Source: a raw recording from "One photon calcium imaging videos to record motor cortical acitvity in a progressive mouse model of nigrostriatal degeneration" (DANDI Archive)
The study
The authors image motor cortex (M1) repeatedly in MitoPark mice, which gradually lose nigrostriatal dopamine neurons, and in control mice, at several ages, during a reach-to-grasp task.

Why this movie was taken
It is one of many longitudinal recordings and was not chosen for what it shows. MitoPark mouse ncb1841, 18-week age point, moves freely; no reach times are given. Excitatory neurons, listed as layer 5 intratelencephalic, express GCaMP6f (AAV9-CaMKII), brighter when calcium rises as a neuron fires. A head-mounted one-photon microscope views M1 from the side through a prism GRIN lens. Left: fluorescence with out-of-focus glow; any vessels look dark. Right: same field, local dF/F minus its 25 px blur, which removes field-wide changes, zeroed at each pixel's 25th percentile; black -0.2%, white +3.0%. Active neurons appear as bright spots; vessel edges can show with motion or width changes. Recorded at 20 Hz, 7 raw frames averaged per frame (about 0.35 s), so fast events are blurred. Excerpt of 59.45 s (raw frames 9526-10722 of 25535). No motion or bleaching correction; scale not recorded; picture may be rotated or mirrored.

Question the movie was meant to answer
How are M1 neurons active at this age in this model, and how does this compare with other ages and with controls?

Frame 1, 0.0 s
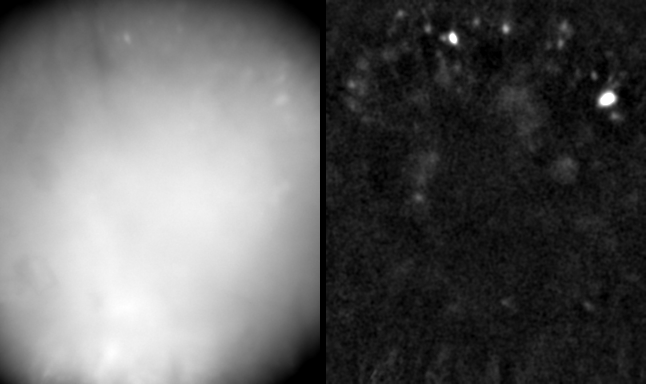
Excitatory neurons in motor cortex, listed as layer 5 intratelencephalic cells, are firing sparsely here, with two cells clearly ahead of their neighbours. Such cells project within the cortex and to the striatum, helping turn movement plans into reaches; the CaMKII promoter marks excitatory neurons generally, so the projection class rests on the listing. Their excitability and plasticity are normally shaped by dopamine, directly through a modest midbrain input to M1 and indirectly through basal ganglia-thalamus loops. In MitoPark mice, loss of the mitochondrial factor Tfam makes dopamine neurons fail gradually. In other work, striatal dopamine is already falling by 12 weeks, while cortical dopamine is not significantly reduced until about 24 (PMC3744561), so at 18 weeks the indirect route is probably the more affected; this movie measures neither. The recording probes how M1 firing looks at that stage.

When a neuron spikes, calcium enters and GCaMP6f brightens, then fades over hundreds of milliseconds, so a bright soma probably marks a recent burst. Two compact somata exceed the dF/F range, while about a dozen fainter spots in the same end of the field suggest weaker or deeper activity. Broader soft patches are probably defocused cells or neuropil. The strongly fluorescent remainder shows almost no local change; its glow reflects baseline indicator and scattered light, so active cells could be hidden there. One frame cannot reveal firing rates, synchrony or a disease effect.

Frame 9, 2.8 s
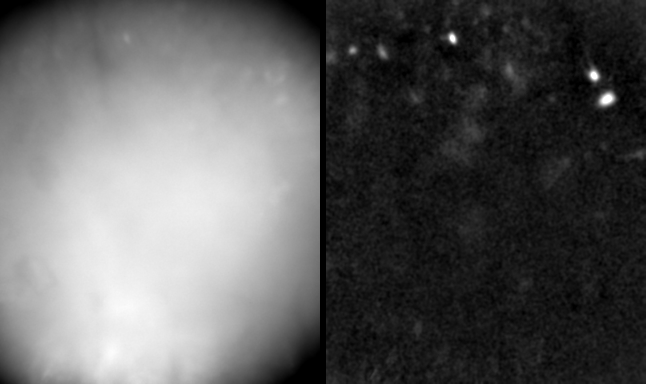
A third neuron has joined the two leading cells, while much of the weaker activity around them has died down. This cell, the neighbour of the brightest soma, was faint at first, climbed over roughly two seconds and then levelled off near 4% above baseline, which suggests repeated spikes adding calcium as fast as pumps and exchangers remove it. A thin streak leaving its soma may be a dendrite.

The two original cells still look equally bright only because they exceed the display range. Their fluorescence in fact falls smoothly from the first frame, from about 5.5% to 3.6-3.8% by 2.8 s, so both probably passed their peak before this excerpt began. The decline is much slower than GCaMP6f's usual fade after a brief burst, so either their firing is tapering off or calcium clears slowly in strongly loaded or indicator-rich cells.

Two smaller cells farther along the same end also brighten as several others fade, so the active group is changing membership rather than rising together. The soft patches also shift, probably reflecting out-of-focus cells or neuropil. Without reach times, none of this can be tied to movement.

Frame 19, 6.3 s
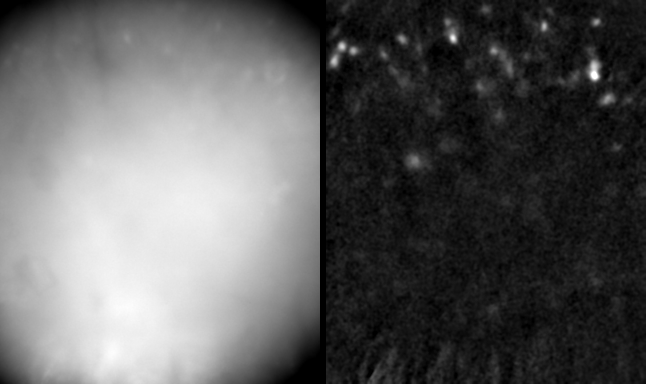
Activity is passing from a few strongly active neurons to a larger, weaker group. The brightest soma looks steady until about 3.8 s because of the display ceiling, but its calcium has been falling since the start, with a half-time near 4 s, and is down to about 1.6% by 6.3 s. Its calcium can therefore be cleared, which argues against a cell stuck high, although so smooth and slow a decline fits slow clearance as well as tapering firing. Its neighbour holds a plateau until about 5 s and then begins to decline, and by 5.2 s a second spot abuts it, either another soma or its proximal dendrite.

Two other neurons, weaker at 2.8 s, flare by 3.5-3.8 s and have lost about half their signal by 5.2-5.6 s, as expected for short bursts. From about 4.2 s, many small cells at the same end brighten at staggered times, and a softer, probably defocused cell farther into the field rises and persists. This suggests a loosely timed rise in shared input rather than one synchronous volley.

Streaks at the opposite edge, strongest at 6.3 s, probably mark tissue motion, but the recruited cells stay lit at 5.2 s without them, so motion alone does not explain them.

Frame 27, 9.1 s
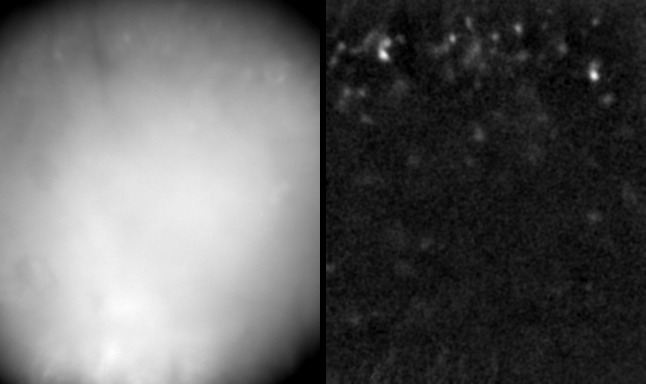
The active group keeps turning over: the earlier recruits wind down while a different set starts firing, so the loosely timed rise has not grown into one population-wide event. The small cluster at the field's side edge holds until about 8.0 s, then dims. Next to it, a neuron that had flared at 3.5 s and nearly faded by 8.4 s fires again, and is among the brightest by 9.1 s. So turnover here includes cells returning after a few seconds' rest. Its climb over less than a second fits a building spike train, and the curved, two-lobed shape could be two adjoining somata or one soma with its proximal dendrite.

The softer cell deeper in the field fades from 6.6 s and is nearly gone by 8.7 s, while a fainter neighbour joins it briefly around 7.3-8.0 s. A few other weak cells appear there from 8.0 s, so the quieter region is not silent.

One soma stays strong throughout, but its calcium has fallen by about a third from its plateau by 9.1 s. That slow decline fits firing that tapers or calcium that clears slowly in this cell. Tissue motion peaks near 6.6 s, but the new pair brightens as streaking weakens, arguing against a motion artefact.

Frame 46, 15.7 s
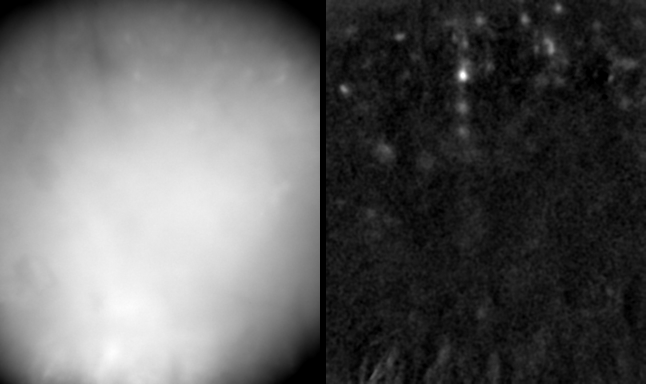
The active group has turned over again, and by 15.7 s a narrow file of spots lights up where little was active before. Its brightest spot probably marks a strongly firing soma, which has climbed steadily since 14.7 s. The fainter beads in line with it lie on its deep side, whereas the thin streak at 2.8 s ran from its soma the other way, so an apical dendrite is an unlikely reading for them; separate cells stacked in a column or a descending dendrite fit better. A softer glow appears along the same line by 14.7 s, so activity there was building before the sharp spots emerged. Motion streaks accompany the file at 15.7 s, but similar streaking at 12.6 s produced no such pattern.

Before this, a row of small neurons peaks around 10.1-11.2 s and winds down. One cell flares at 11.2 s and has lost nearly half its signal by 12.6 s, while an edge cell stays high from 10.1 to 13.6 s, then fades.

The long-lasting soma, declining since about 5 s, is down to roughly a quarter of its peak by 12.6 s and reaches baseline only near 15 s. Clearance is therefore not permanently blocked, but a fade of about ten seconds could be tapering firing, slow clearance or both.

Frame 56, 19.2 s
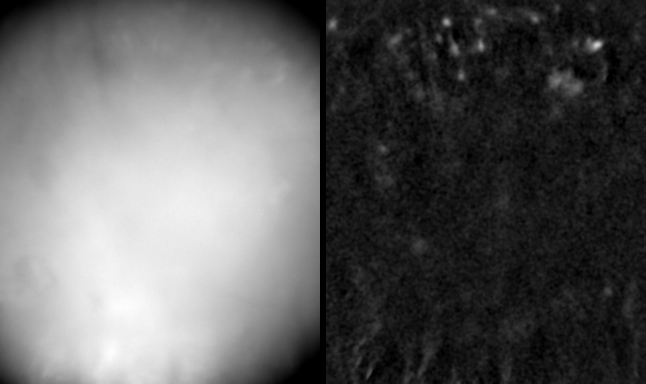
The neuron at the head of the file keeps firing strongly until about 16.8 s, then winds down. Its signal halves in just under 2 s and about a third is left by 19.2 s. It stayed bright at 16.4-16.8 s while motion streaks nearly vanished, which supports real activity. The beads in line with it go first: the farthest falls from 15.7 s and the nearer from 16.1 s, while the soma is still climbing to its peak at 16.4 s. A thin dendrite clears calcium faster than its soma, but should keep refilling while the soma's calcium rises, so separate cells stopping in turn fit better.

Firing meanwhile passes to other cells. Deeper in the field, one neuron flares at 17.1-17.5 s and is mostly gone a second later. Another, already weakly active from 15.7 s, strengthens to a peak at 17.8 s and then lingers as it fades. A compact cell near the side edge builds from 17.5 s and stays bright.

The broad patch lit beside it at 19.2 s is less certain. A compact spot was there at 18.2 s, suggesting activity, but adjoining dark and bright edges and renewed streaking suggest displaced tissue contributes.

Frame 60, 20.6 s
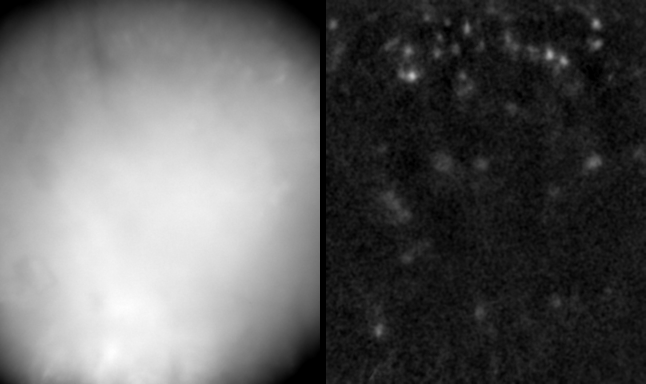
Neurons are being recruited deeper into the field, making this the broadest spread so far, although no more cells are strongly active than around 5-10 s, when nearly all were in the upper group. A compact cell in the upper group rises steadily from 19.6 s and is among the brightest by 20.6 s, with a second spot now abutting it. A short row of neurons near the side edge follows from 19.9 s. In the usually quiet depth, a soft patch and a small cell build from 19.9 s, and several more cells join by 20.3-20.6 s. One of these, toward the side edge, is the neuron that flared at 17.5 s, now firing a second time. This near-coincidence over about a second suggests a shared rise in cortical or thalamic drive, perhaps linked to behaviour, though neither input nor behaviour is visible. The onsets are still staggered, and some earlier cells dim meanwhile. Motion streaks weaken as the cells brighten, so displacement is an unlikely cause.

The doubtful broad patch outlasts the strongest streaking and fades over about a second, which makes calcium activity more likely, although the dark area beside it leaves some displacement possible.

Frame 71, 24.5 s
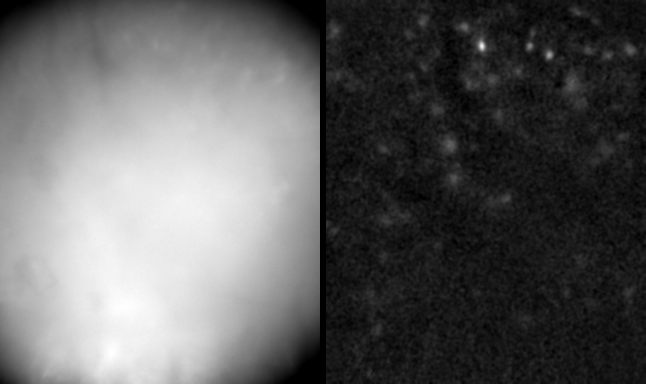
The broad recruitment breaks up over about 2 s, and strong firing narrows to a few neurons. The compact pair in the upper group stays bright until 22.0 s, then fades by 23.8 s. In the usually quiet depth, the soft patch dims from about 22.0 s, while a cell toward the side edge peaks near 21.3 s and is almost gone by 23.8 s. These spread-out endings fit a shared drive that wanes while each cell follows its own spike train, rather than a common shut-off.

Recruitment continues meanwhile. More upper neurons and one deeper cell light at 22.0 s, mostly briefly; the deeper one had already fired around 16-18 s, so it too was re-recruited within seconds. One upper soma climbs to become the brightest by 23.1 s, joined by two neighbours. All three pass their peaks at 23.4-23.8 s and by 24.5 s have lost a quarter to a half of their signal, so their firing is probably already winding down.

A diffuse central glow at 22.0-22.4 s gives way to smaller soft spots, probably defocused somata emerging from neuropil or scattered signal. Motion streaks overlap the glow's start, but the later spots persist when streaking is weak.

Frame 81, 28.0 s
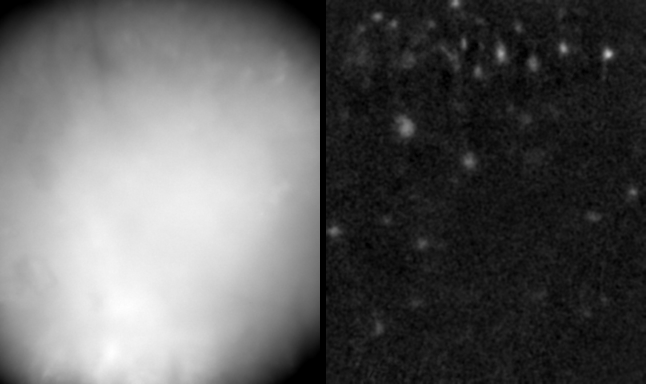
Firing drops to a brief lull, then a new group of neurons takes over. The three leading upper cells, already declining at 24.5 s, are faint by 25.5 s. Strong tissue motion at 25.2 s may have blurred or defocused them, but they stay weak once it eases.

At 26.2 s three upper neurons light close together around the fading former leader, and a fourth joins by 26.6-26.9 s. Some decline by 28.0 s as others build beside them, and by then a row of active somata reaches the side edge, where the outermost cell is brightest. Onsets spread roughly outward from 25.9 to 27.6 s, but the cell just inside the edge comes on last, so this is not a strict sweep. The ordering might reflect local excitation or shared input arriving at different times; one episode cannot separate these from chance. A thin link above one soma at 26.9-27.3 s may be its dendrite.

Deeper, one cell peaks near 26.9 s and fades, while two soft, probably defocused somata climb from 27.3 s. Streaking has nearly gone by 28.0 s, supporting real recruitment.

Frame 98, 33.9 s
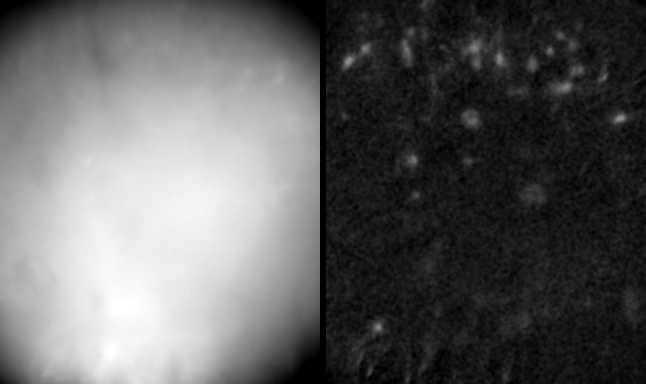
The row of upper neurons has largely wound down by 29.0 s, and firing has restarted in a different, scattered set. By 30.1 s an upper soma is strongly active, with signal above it that could be its apical dendrite or another cell; it fades over the next 2-3 s. Another upper cell, toward the opposite side, stays bright from about 30.1 to 32.9 s, so brief bursts and longer spike trains coexist.

Of the two soft cells deeper in the field, one persists past 29 s and then fades. The other dims by 29.0 s, brightens again at the same site by 31.8 s, then declines. That return suggests the cell dropped out and was re-recruited, so turnover does not mean each neuron fires only once.

By 33.9 s many upper neurons are active again and two broader, probably defocused somata have appeared deeper. Renewed motion may exaggerate the elongated upper spots. A cell near the far edge was already bright at 30.1-30.8 s, before streaking strengthened there, supporting real firing.

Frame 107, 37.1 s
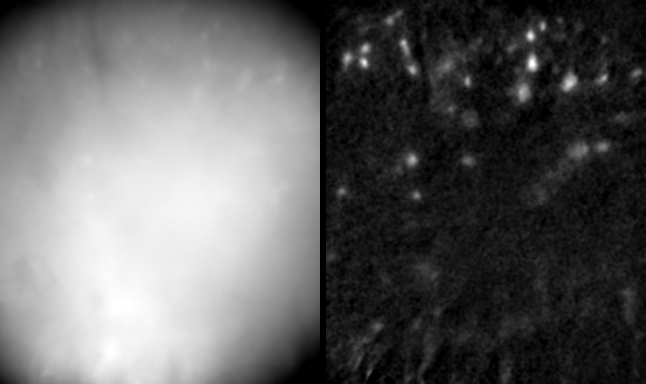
Recruitment is widening again, with several strong upper neurons leading while a scattered deeper set keeps turning over; clearly active cells nearly double between 35.0 and 37.1 s. One upper soma, weak at 35.0 s, climbs steadily and is among the brightest by 36.4 s. By 37.1 s a second spot above it and a third below have sharpened into a file, either separate neurons recruited in turn or partly one cell's dendrite. A nearby soma, already high by 35.0 s, keeps strengthening slowly, suggesting sustained firing, and a small group toward the opposite side brightens last.

Deeper, one cell flares by 35.7 s and then declines; it is the cell that fired at 28.0 s and again at 31.8 s, so this is its third bout. A broad, probably defocused soma disappears at 35.0 s and returns by 35.7 s, another case of re-recruitment. Two cells beyond it light from 36.0-36.4 s, and by 37.1 s a faint oblique band links them to it, perhaps a defocused dendrite or active neuropil.

The diffuse upper patch appears as the adjoining vessel's dark edge deepens, so vessel movement or a width change may explain it better than firing.

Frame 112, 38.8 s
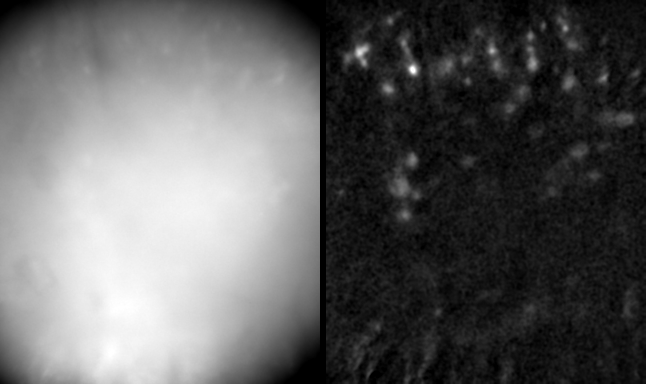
Firing is being handed over again: the upper neurons that led at 37.1 s wind down as a deep cluster and new upper cells take over, while the number of active cells stays high. The bright upper file and the soma beside it dim gradually over more than a second, as expected if spike rates fall while GCaMP6f calcium clears. Deeper, one cell weakens after 37.8 s while a spot beyond it and then a broad, probably defocused soma between them build through 38.5 s. Neighbours starting at different times could reflect local excitation or shared input.

The oblique band strengthens, resolves into beads by 37.8 s, then fades unevenly. Its width and separate remnants favour several defocused cells or neuropil over one dendrite, though a beaded dendrite remains possible.

By 38.8 s an upper soma that was half-lit at 37.1 s and then faded flares again within about half a second, suggesting a fresh burst. The elongated signal leading to it was bright before the soma was, and it lies along the vessel's edge, so it may be another cell or a displaced edge rather than this soma's dendrite. The diffuse patch nearby has condensed and persists as the vessel's dark edge softens, so firing now seems likelier there than I suggested.

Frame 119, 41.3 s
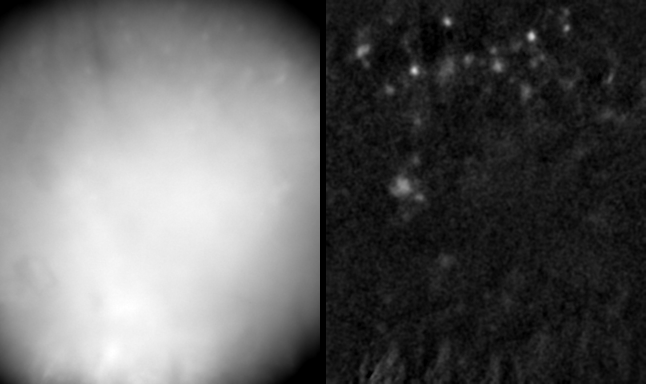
Activity peaks around 39.5 s, then narrows as most upper neurons wind down and a few remain. Several cells crest together: a soma beside the diffuse patch, a softer cell below the file and one near the side edge, which fades by 40.9 s. Motion streaks are also strong near 39.5-39.9 s, so displacement may exaggerate the peak, or movement and firing may have risen together.

The soma that flared at 38.8 s climbs to a peak near 39.5 s and then declines smoothly, losing about half its signal by 41.3 s. One burst followed by slow clearance, or firing that tapers, would both look like this. The elongated signal beside it vanishes by 41.3 s, but it does so as the tissue shifts back sideways, so displacement against the vessel's edge may hide it and it says little about dendritic clearance. In the file, the top spot brightens as the lower one dims, favouring separate neurons over one cell.

In the deep cluster, outer cells fade while the broad soma dims, then recovers by 40.9-41.3 s as streaking eases, suggesting re-recruitment. A new upper cell also joins, and the oblique band disappears.

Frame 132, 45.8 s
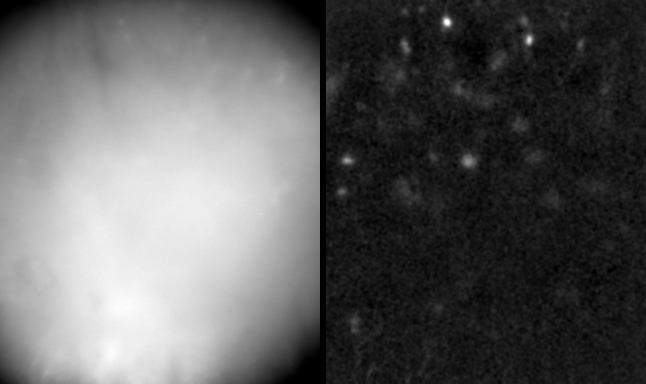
Population activity sinks to a low point around 42.7-44.1 s, then restarts as a sparser set spread farther into the depth. Most of the cells leading at 41.3 s dim over one to two seconds. One upper soma fades to a trace by 43.4 s but flares at the same site by 44.8-45.1 s and is the brightest by 45.8 s, so it was re-recruited. Another dims but stays visible before strengthening again, which suggests its firing slowed rather than stopped.

Deeper, a rounded cell appears by 44.4 s. A compact soma and two neurons near the side edge follow by 44.8-45.1 s, while streaking is weak, supporting real firing. The compact soma is the one that fired at 28.0, 31.8 and 35.7 s, and one of the edge neurons was active at 37.1 s, so the restart draws partly on earlier participants. Their similar timing could reflect shared input, though they are too few to separate that from chance.

The broad deep soma persists past 44 s, then by 45.1 s becomes a larger, fainter ring and fades. A focus change or active neighbours and neuropil could explain that. A diffuse central glow at 42.3-44.4 s, probably neuropil or defocused cells, spans the lull. A soft upper patch at 41.6-42.0 s is nearly gone by 42.7 s; it is brief and coincides with shifting tissue, so displacement may have produced it.

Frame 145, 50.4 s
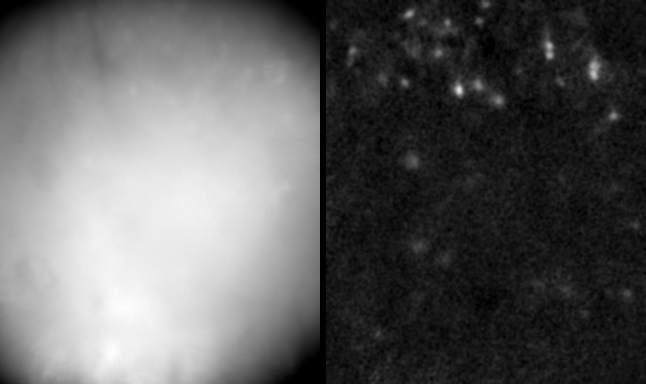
Activity passes from one dominant upper soma, through a quieter phase, to a larger group of upper neurons. The re-recruited soma stays strong until about 47.2 s, then dims over roughly 2 s, as expected when a sustained spike train winds down. A cluster toward one side builds by 47.2 s and fades over the next two seconds.

Meanwhile, a soma at the lower border of the upper group, weak at 47.2 s, climbs steadily to become one of the brightest by 50.4 s. Two neighbours join it only after 49.7 s, so local excitation or shared input may be spreading activity there. Two stacked pairs toward the opposite side sharpen just as late, though the lower spot of one begins to rise near 48.6 s. That pair sits exactly where the long-lasting soma and its abutting spot were active in the first 15 s, so those cells have probably been re-recruited after more than 30 s of quiet. Nearby single spots argue against motion doubling, leaving adjoining somata or a soma with its dendrite.

Deeper, the rounded cell is gone by about 46.5 s. The compact soma has halved by 47.2 s, and a diffuse glow briefly overlies it at 48.3 s, probably neuropil or defocused cells. A soft neighbour weakens, then returns at 49.0 s, another re-recruitment.

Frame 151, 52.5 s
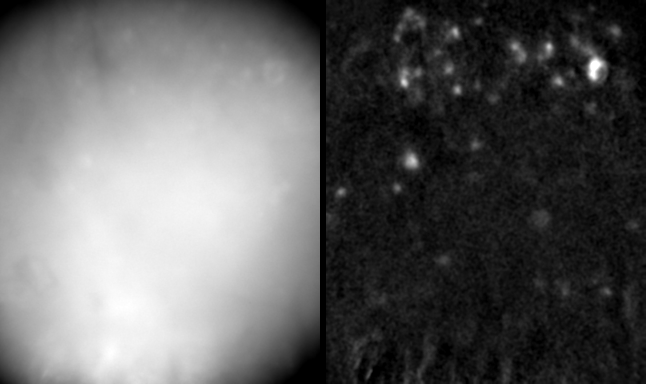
Recruitment widens again, but through different neurons. At the lower border of the upper group, the two late joiners fade within about a second while the lead soma dims slowly, so the spread I suggested there did not continue. From 51.4 s other upper cells build instead: a soma toward the side edge, then an abutting pair and a small group toward the opposite side by 51.8 s.

The deep soft soma climbs steadily for 2 s, as expected if continued spiking adds calcium faster than it clears. Two small cells near its side of the field, another between it and the upper group, and a broad, probably defocused soma join by about 51.8-52.1 s. These staggered onsets begin before streaking strengthens, favouring a loosely shared rise in input over displacement.

In one stacked pair the upper spot outlasts the lower, favouring separate cells. The other pair surges by 52.1 s, probably from stronger firing, but its ring at 52.5 s overlies a ring in the fluorescence as motion grows, so displacement likely adds to it.

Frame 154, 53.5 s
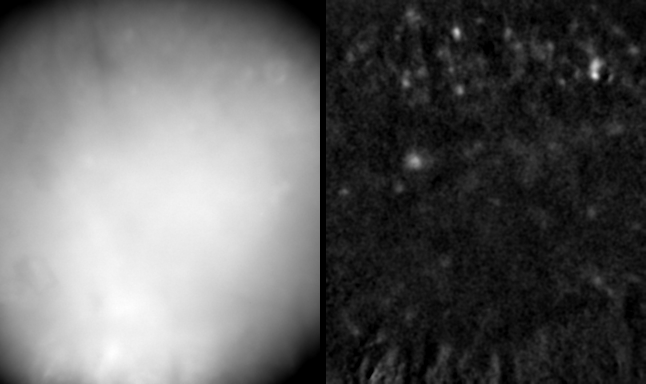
The widened recruitment collapses within about a second, leaving strong calcium signals in only a few neurons. Most upper cells, including the abutting pair and the group toward one side, dim progressively from 52.8 s, as expected if spike rates fall and GCaMP6f calcium clears. Deeper, the broad, probably defocused soma is nearly gone by 53.2 s and the small cells fade with it. These endings are closer together than the onsets were, perhaps because a shared input waned. Streaking is weak at 53.2 s, when the decline is already clear; renewed motion at 53.5 s probably exaggerates it by smearing upper cells.

One upper soma stays bright, and the lead soma at the lower border and the deep soft soma lose signal slowly, suggesting firing that continues or tapers. The surged pair also persists through the weak streaking, supporting real activity, but the dark notch beside it at 53.5 s confirms that displacement contributes. A faint mid-depth haze could be neuropil, defocused cells or motion.

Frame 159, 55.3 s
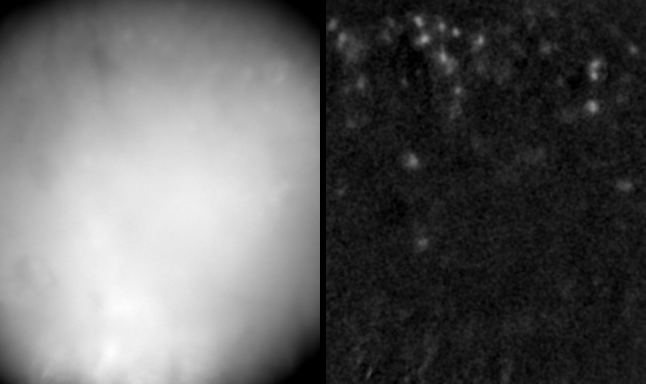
New upper neurons replace those that dropped out, but overall activity stays low through this interval, so this is turnover more than recovery. A soft soma above the lead soma at the lower border lights by 54.2 s, with a spot below, forming a short file. From 54.6 s several compact somata above it climb steadily, and others build toward the side edge; most are not the cells that led just before. Streaking is almost gone as this starts, so displacement cannot explain it; the staggered climbs again suggest loosely shared input.

The soma that stayed bright through the collapse fades gradually, while the deep soft soma, after falling, holds at about half its peak, so its firing has probably slowed rather than stopped. The surged pair also weakens but outlasts most of its dark notch, strengthening the case for real calcium activity there. A neuron just below it flares between 54.9 and 55.3 s, suggesting an abrupt burst.

Deeper, one small cell fades while a near neighbour builds from 54.9 s. The mid-depth haze only shifts and thins, so it remains unresolved.

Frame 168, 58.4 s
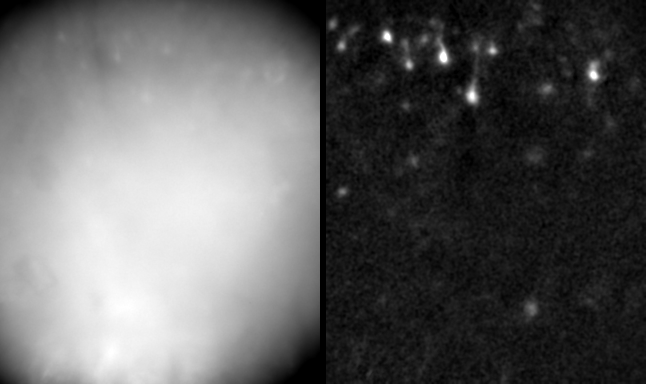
Overall activity climbs again and concentrates in a few strong neurons, whose calcium signals now reveal pyramidal-cell shape. One upper soma, rising since about 54.6 s, steps up again after 57.0 s and becomes very bright. At the group's lower border, a soft, probably defocused soma peaks around 56.0-56.3 s and fades as a sharper neighbour climbs from 56.7 s to rival the brightest. Both bright somata, and a weaker third, have thin processes running roughly parallel away from the quieter depth, probably apical dendrites filled with calcium by backpropagating spikes. Streaking wanes as they sharpen and the somata also emerge in the fluorescence, so motion is an unlikely cause. This strengthens the dendrite reading for thin processes that run this way from a soma, though not for every file of spots.

Another compact upper soma flares by 58.1 s. The surged pair narrows to one strong spot, and the neuron below it fades, fitting a short burst. Deeper, a side-edge cell that fired before at 37.1, 45.8 and 52.5 s peaks again near 57.0 s and weakens, while a soft distant cell stays active from 56.0 s.

